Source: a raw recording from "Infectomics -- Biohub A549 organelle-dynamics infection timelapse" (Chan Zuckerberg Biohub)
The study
Live A549 human lung adenocarcinoma cells carrying fluorescent reporters are imaged in 3D over time on Mantis, a combined label-free and light-sheet microscope. With this marker the archive holds 45 dengue virus fields (MOI 5, five wells) and 9 uninfected control fields (one well). Fields of one well can overlap, so they are not independent replicates.

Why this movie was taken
It is one dengue field (MOI 5) from a collection on organelle dynamics during infection; nobody chose it for what it shows. Left panel: fluorescence, green = SEC61B (endoplasmic reticulum), magenta = pAL40 (viral infection reporter). From general knowledge, not the record, such sensors are anchored in the endoplasmic reticulum and move into the nucleus once the viral protease cuts them. Right panel: label-free phase of the same field, one plane. There are 67 frames, 30 min apart, from 3 to 36 h after infection (taking the archive's hours post perturbation as the first frame); 0.227 µm per pixel. Fluorescence is a projection that may not span the cells' whole depth, shown at fixed contrast with gamma 0.7; the brightest parts can saturate. Bleaching, drift and focus are uncorrected.

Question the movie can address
Do the distribution and brightness of the reporter and the ER marker, and the cells' shape and number, change over this period, and if so when and in which cells?

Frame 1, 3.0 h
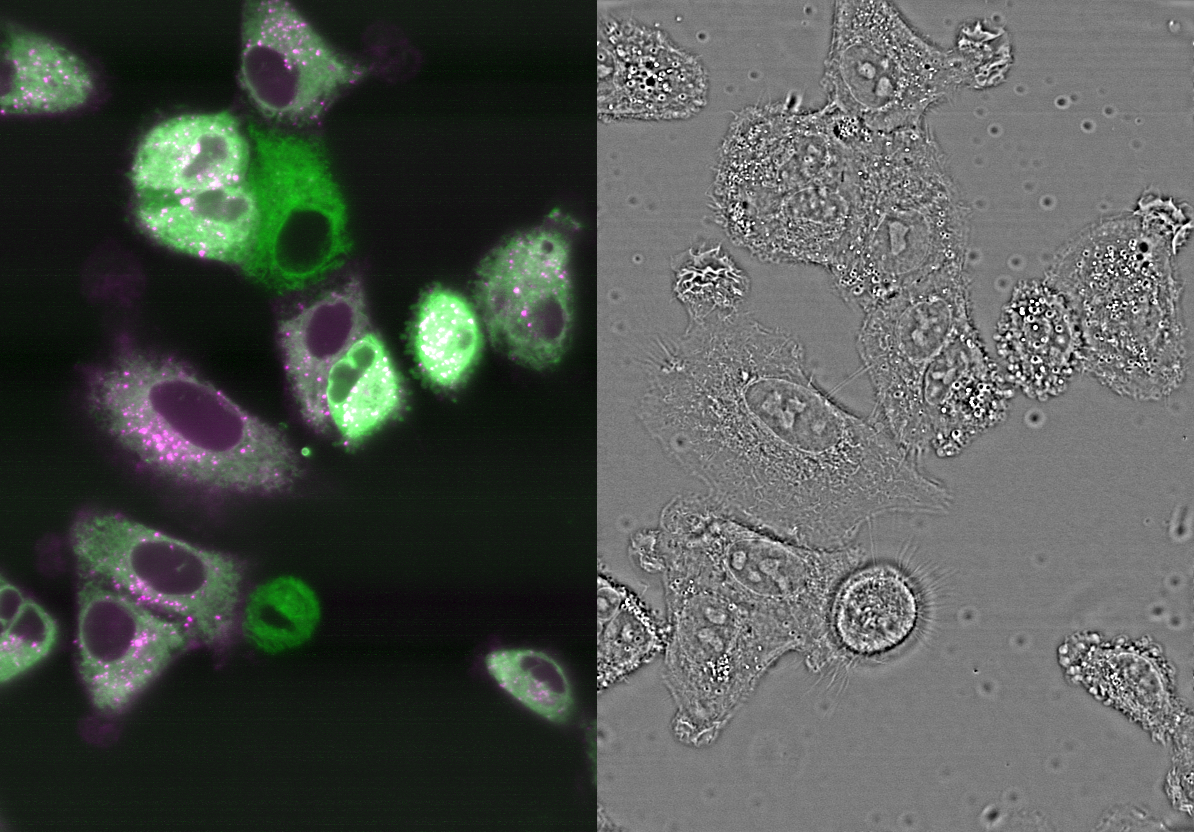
These are A549 lung epithelial cells exposed to dengue virus, a positive-strand RNA virus that depends on the endoplasmic reticulum (ER). Host ribosomes translate its genome into one polyprotein threaded through the ER membrane. SEC61B belongs to the Sec61 translocon, so it marks the membrane where this happens. In other work, the viral NS2B-NS3 protease cuts the polyprotein, and replication compartments form as ER invaginations. If pAL40 works like similar sensors, that protease would also free it to enter the nucleus, so the movie can ask when protease activity appears in each cell and whether the ER reorganises.

At 3 h, no cell shows clear nuclear accumulation. pAL40 lies mostly in the cytoplasm with SEC61B and in bright puncta, perhaps lysosomes or aggregates, while nuclei stay dimmer; their faint signal may be out-of-focus light or a little free reporter. This fits infection too early for much protease, but cannot show which cells are infected. Expression varies widely: the spread cell beside the bright, lobed-nucleus pair has SEC61B but almost no pAL40, so it cannot report infection. The rounded cell, also nearly reporter-free, is probably in metaphase: retraction fibres anchor it, and its ER is excluded from a central bar where chromosomes would align. Most others are spread with intact nuclear envelopes; several compact ones are packed with vesicles or droplets.

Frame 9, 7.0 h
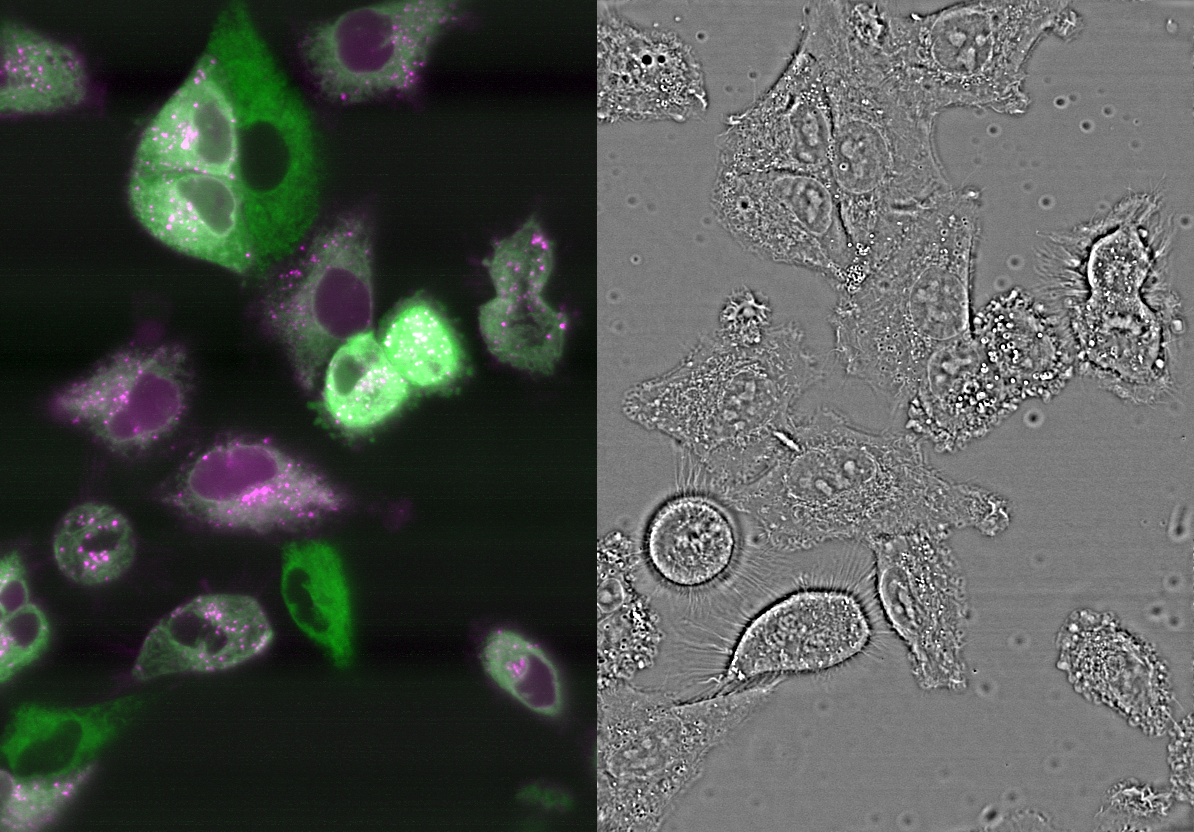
Cell division dominates this interval, so early infection has not stopped these cells from cycling. The metaphase call holds: by 3.5 h the rounded SEC61B-only cell had split into two daughters, which re-formed nuclei and spread. The large pAL40-rich cell divided between 5.5 and 6.5 h. At 7 h the cell at the right edge of the group is pinched by a cytokinetic furrow, and the two neighbours by the SEC61B-only daughter have rounded on retraction fibres. One is probably in mitosis, with its ER excluded from a central zone; the other is perhaps just entering.

The daughters of the pAL40-rich cell now have brighter nuclear pAL40 than most neighbours, and the mother's nucleus may already have brightened slightly. Early protease cleavage could explain this, but so could reporter captured as nuclear envelopes re-formed, or compact, thicker cells. Whether it persists once they spread should help separate these. Elsewhere nuclei stay dimmer than cytoplasm, and the ER shows no clear rearrangement beyond mitosis and spreading.

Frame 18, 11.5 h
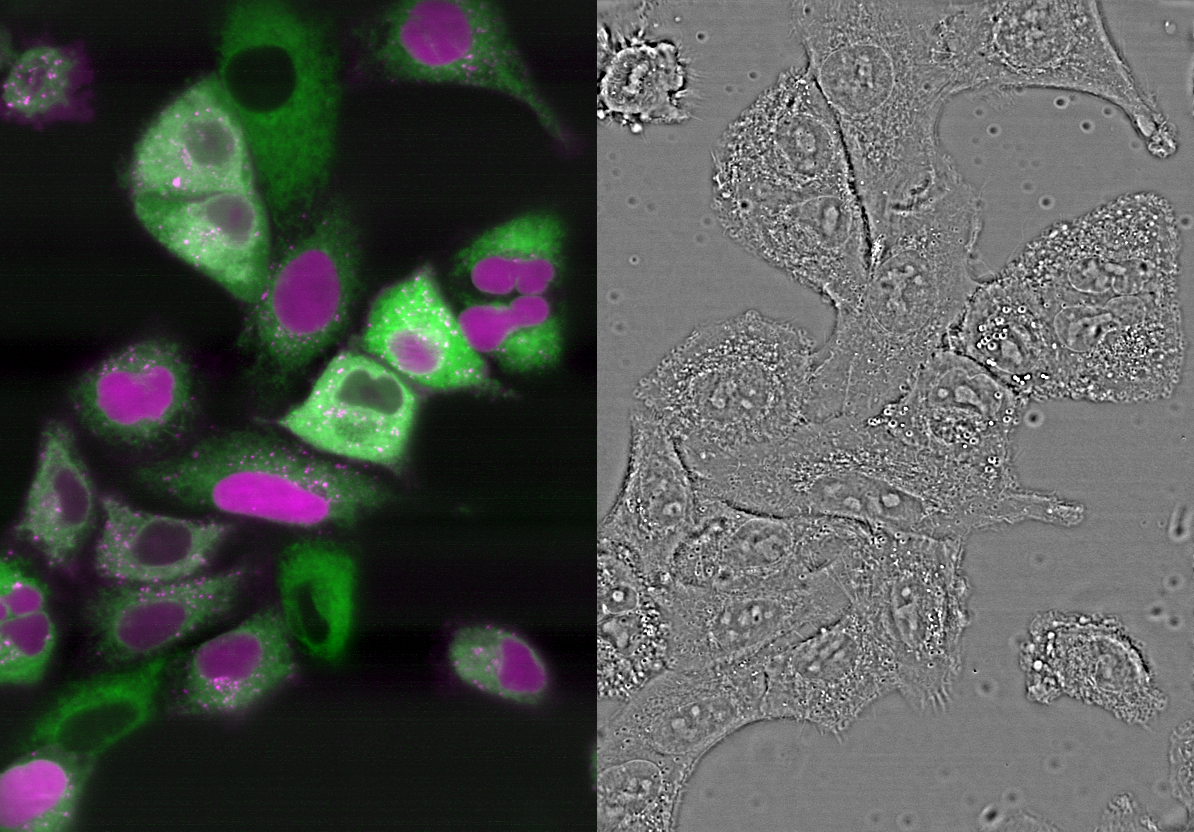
Viral protease activity has probably become detectable in many of these cells, first in the daughters of the pAL40-rich cell. In the daughter with the elongated nucleus, nuclear pAL40 overtakes the cytoplasm by about 8.5 h and is roughly five times brighter by 11.5 h, while cytoplasmic pAL40 falls by more than half and leaves SEC61B behind. That reciprocal change suggests relocation: accumulating NS2B-NS3 would cut the ER-anchored sensor, and nuclear pores import the freed part. A similar sensor in another cell line began filling nuclei about 8 h after dengue infection [PMC9640912]. Its sister, with the now indented nucleus, and both daughters at the right edge follow a similar course. Because the two sisters' nuclear signal kept rising as they spread, their brightness at 7 h probably marked early cleavage, though recapture at mitosis may have added to it.

Timing varies between cells, probably with viral dose and replication rate. In the bright compact pair, one nucleus fills from about 10 h while the other stays dark. Both rounded cells had divided by 7.5 h; their four daughters lag, with nuclear pAL40 rising most clearly in one. At the upper-left margin, a cell with nuclear pAL40 has contracted by 11.5 h with its reporter dispersed, probably in mitosis. SEC61B-only cells remain uninformative. The ER shows no consistent collapse, so reporter activation precedes overt damage.

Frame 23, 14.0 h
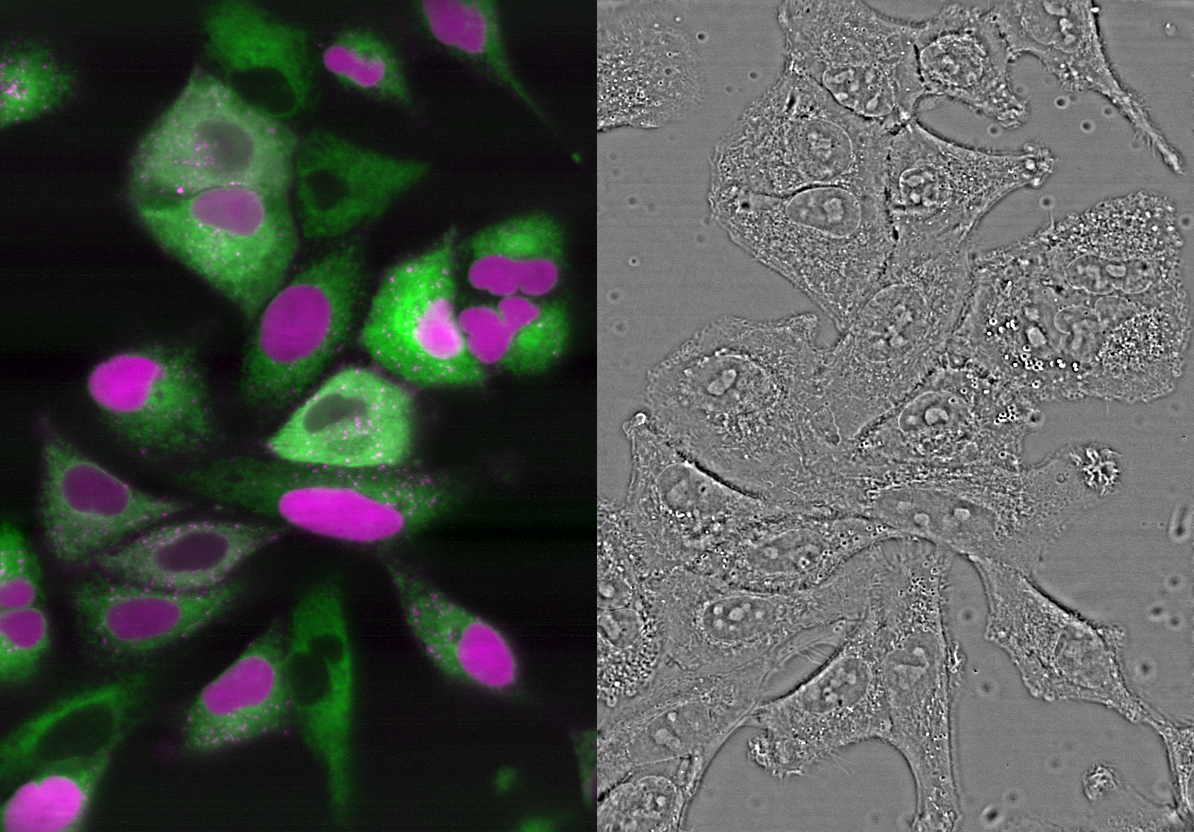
Viral protease activity continues to spread unevenly through the group, and reporter-positive cells can still divide. The cell with nuclear pAL40 at the upper edge rounded at 12 h and its pAL40 dispersed; by 12.5 h two daughters had formed, and both again hold nuclear pAL40. The upper-left margin cell likewise shows a refilled nucleus by 12 h. Envelope breakdown probably released soluble, already cut reporter, which the re-formed nuclei imported, so nuclear signal in newborn daughters need not mean fresh cleavage. The spread SEC61B-only cell also divided, by 13 h.

Beside it lie two pAL40-rich cells that have been neighbours since 3 h, probably sisters born before the movie began and distinct from the daughters seen to form at 6.5 h. The lower of them now gains nuclear pAL40 as its cytoplasm shifts toward SEC61B, with no division to explain it; the upper lags. Two of the four later daughters have clearly brightened. In the bright compact pair, one nucleus becomes intense while its partner stays dark, despite ample reporter.

In the indented-nucleus cell, pAL40 intensifies while the nucleus becomes eccentric, its concavity facing the ER-rich cytoplasm. Perinuclear membrane build-up could cause this, but centrosome or Golgi positioning could too. There is no general ER collapse or cell loss.

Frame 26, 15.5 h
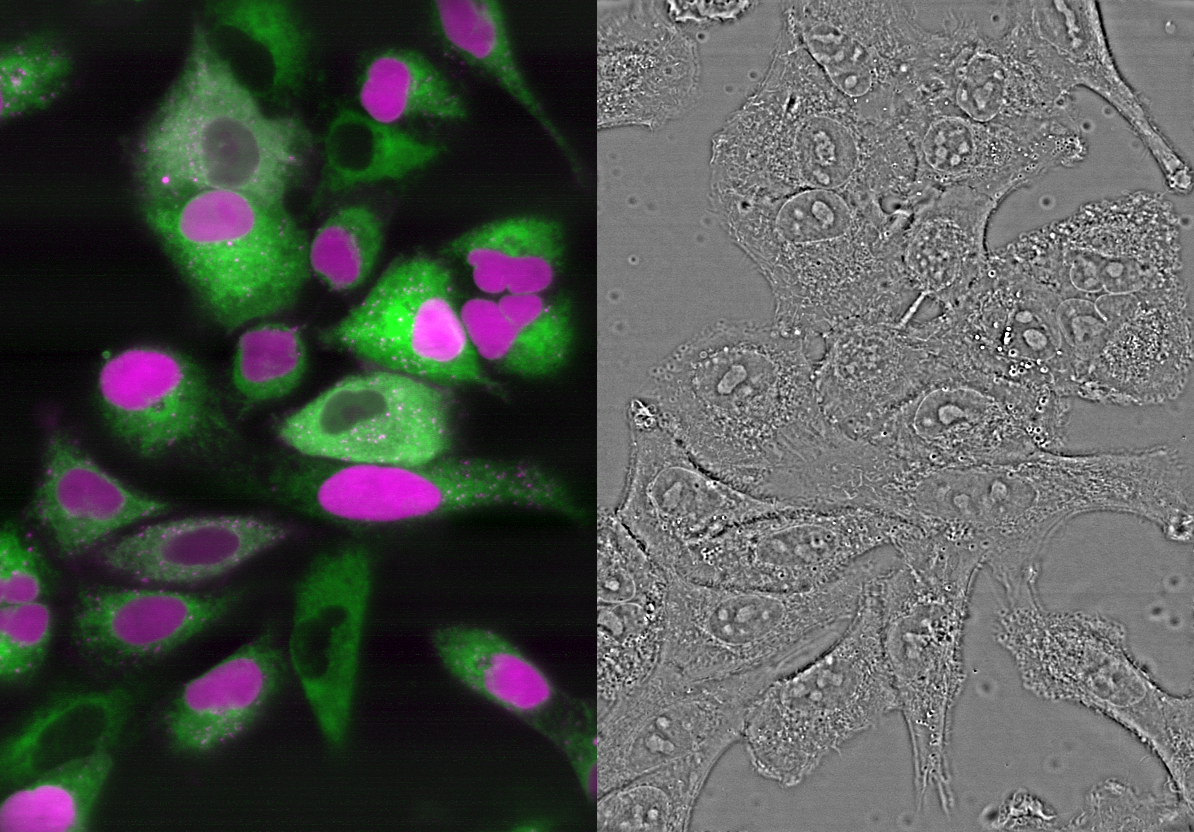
A third reporter-positive cell completes division, showing again that detectable protease activity does not block mitosis. The cell between the lower pAL40-rich sister and the bright pair loses its nuclear pAL40 by 14.5 h, when the reporter floods the cytoplasm and ER strands border dark, probably chromosome-filled patches. It is round on retraction fibres at 15 h and has two daughters by 15.5 h, apparently still joined by a thin bridge. Both already concentrate pAL40 in their nuclei, within an hour of its dispersal; this fits re-import of inherited cleaved reporter rather than new cleavage.

The indented nucleus rounds out between 15 and 15.5 h, so lasting perinuclear membrane build-up is now less likely; a mobile centrosome or Golgi, or nuclear rotation, fits better. In the bright pair, SEC61B forms a compact bright focus beside the pAL40-filled nucleus, perhaps reorganised ER or simply thicker cytoplasm. Its partner still shows no activation. The lower pAL40-rich sister brightens slightly more, while the upper lags.

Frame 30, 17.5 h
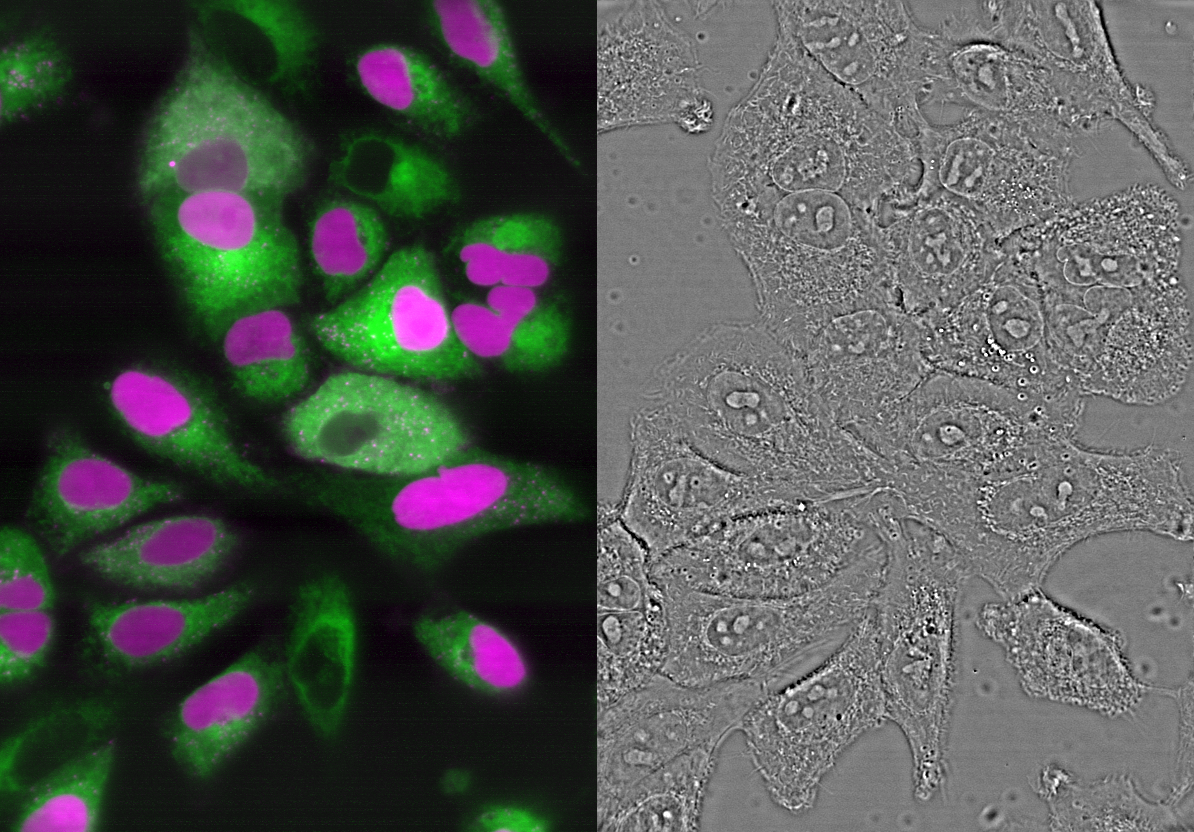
Viral protease activity is probably now appearing in the upper pAL40-rich sister, which had lagged: its nucleus changes gradually from reporter-poor to modestly reporter-filled between 16 and 17.5 h, although its cytoplasm still holds plenty. Without a division here, slow cleavage and import explain this better than post-mitotic recapture. The unactivated member of the bright pair still excludes pAL40 from its nucleus, so it is either uninfected or further behind.

The lower sister gathers SEC61B into a bright patch beside its nucleus by 17.5 h, and the bright pair's activated member keeps a similar focus. This may be ER remodelling around replication sites, but thickening next to the nucleus could look alike; a narrowing SEC61B-only cell also gains perinuclear signal.

The newest daughters spread and re-form clear nucleoli; their thin bridge is no longer visible from 16.5 h, probably after abscission. One reshapes a lobed nucleus. No cell visibly dies.

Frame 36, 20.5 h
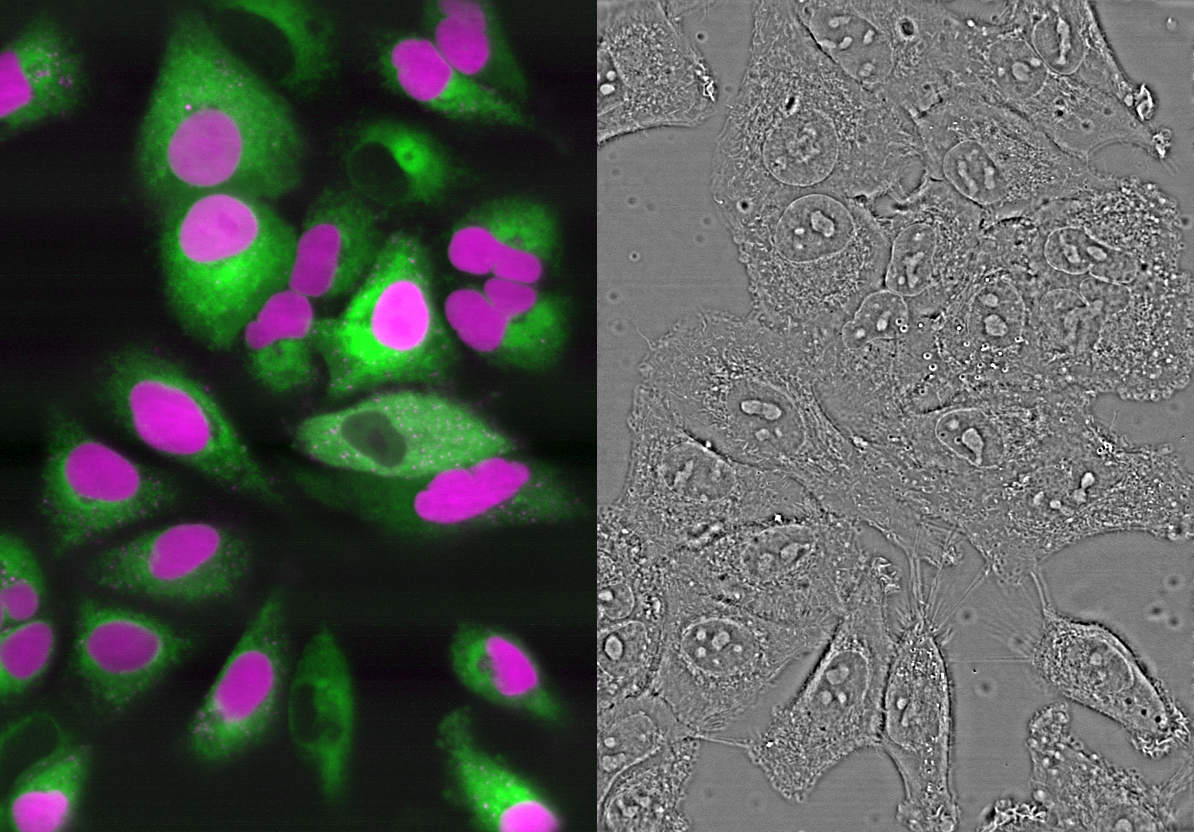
Viral protease activity has probably become well established in the upper pAL40-rich sister: its nucleus fills steadily from 17.5 to 20.5 h as the cytoplasm shifts toward SEC61B, without an intervening division. One of the late daughters, the pale cell at the left of the group, makes the same transfer. The bright pair's unactivated member still excludes abundant pAL40 from its nucleus, so it remains uninfected or delayed.

The activated member keeps its strong juxtanuclear SEC61B patch, and a SEC61B-only cell near the upper sister gains a small focus from about 19 h. The narrow SEC61B-only cell loses its perinuclear crescent, so such patches can be transient and are not proof of replication sites. In the lower-right cell, the nucleus indents around a SEC61B-rich pocket at 20–20.5 h, perhaps pressed by membrane or centrosome.

At the lower-left edge, a cell with nuclear pAL40 contracts on retraction fibres at 19 h with its reporter dispersed, and a nucleus has refilled by 19.5 h, probably another mitosis with one daughter out of view. No death is visible.

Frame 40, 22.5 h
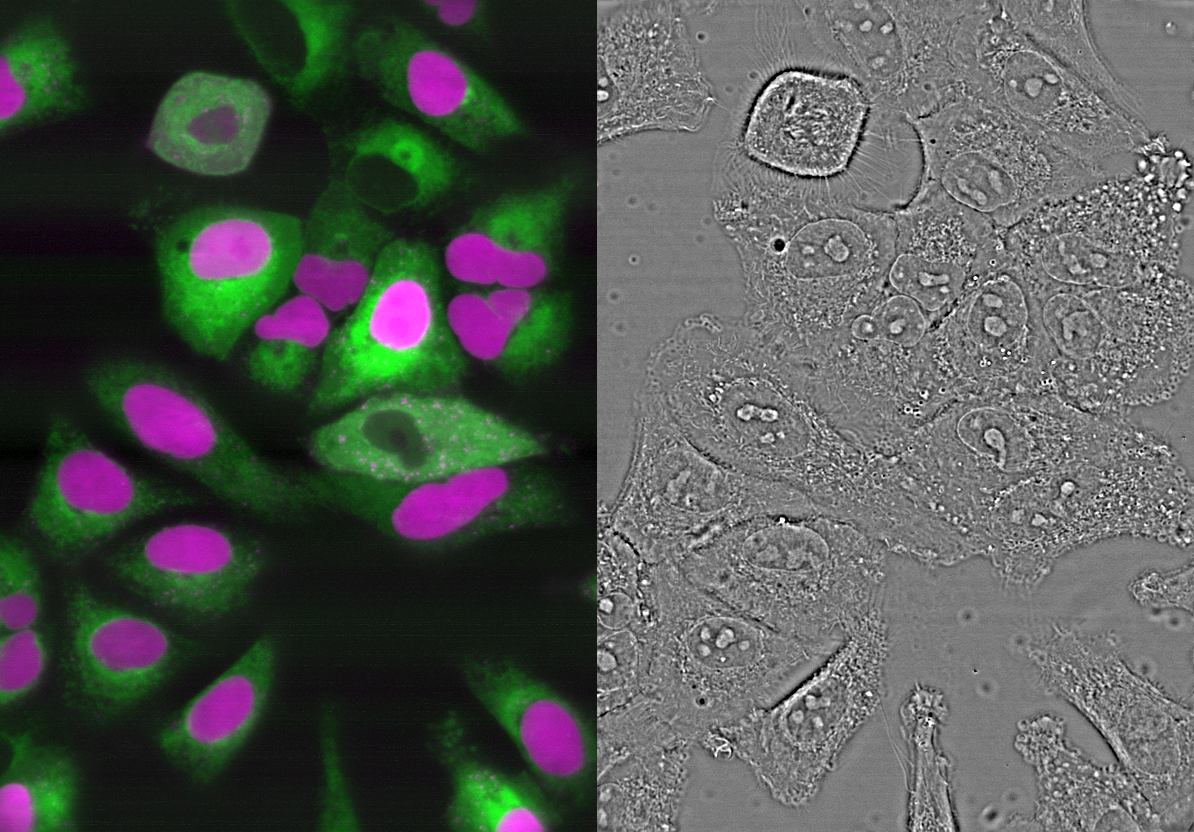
Detectable viral protease activity still does not stop a cell from entering mitosis: the upper pAL40-rich sister, whose nucleus had filled by 20.5 h, now rounds up. Its nucleoli fade into a grainy nucleus by 21.5–22 h and its nuclear pAL40 turns patchy, probably as chromosomes condense. By 22.5 h it is compact on retraction fibres, with pAL40 spread through the cytoplasm and SEC61B excluded from an irregular central zone. Envelope breakdown has probably released the cleaved reporter, so this is not a loss of protease activity.

The lower-right cell's nucleus loses its indentation by 22 h as the cell spreads, so the earlier SEC61B-rich pocket was transient and more likely mechanical than a lasting replication site. The bright pair's unactivated member still excludes pAL40 from its nucleus, while its cytoplasmic puncta become more conspicuous, perhaps through lysosomal turnover or aggregation. The narrow SEC61B-only cell is migrating out of view, not dying.

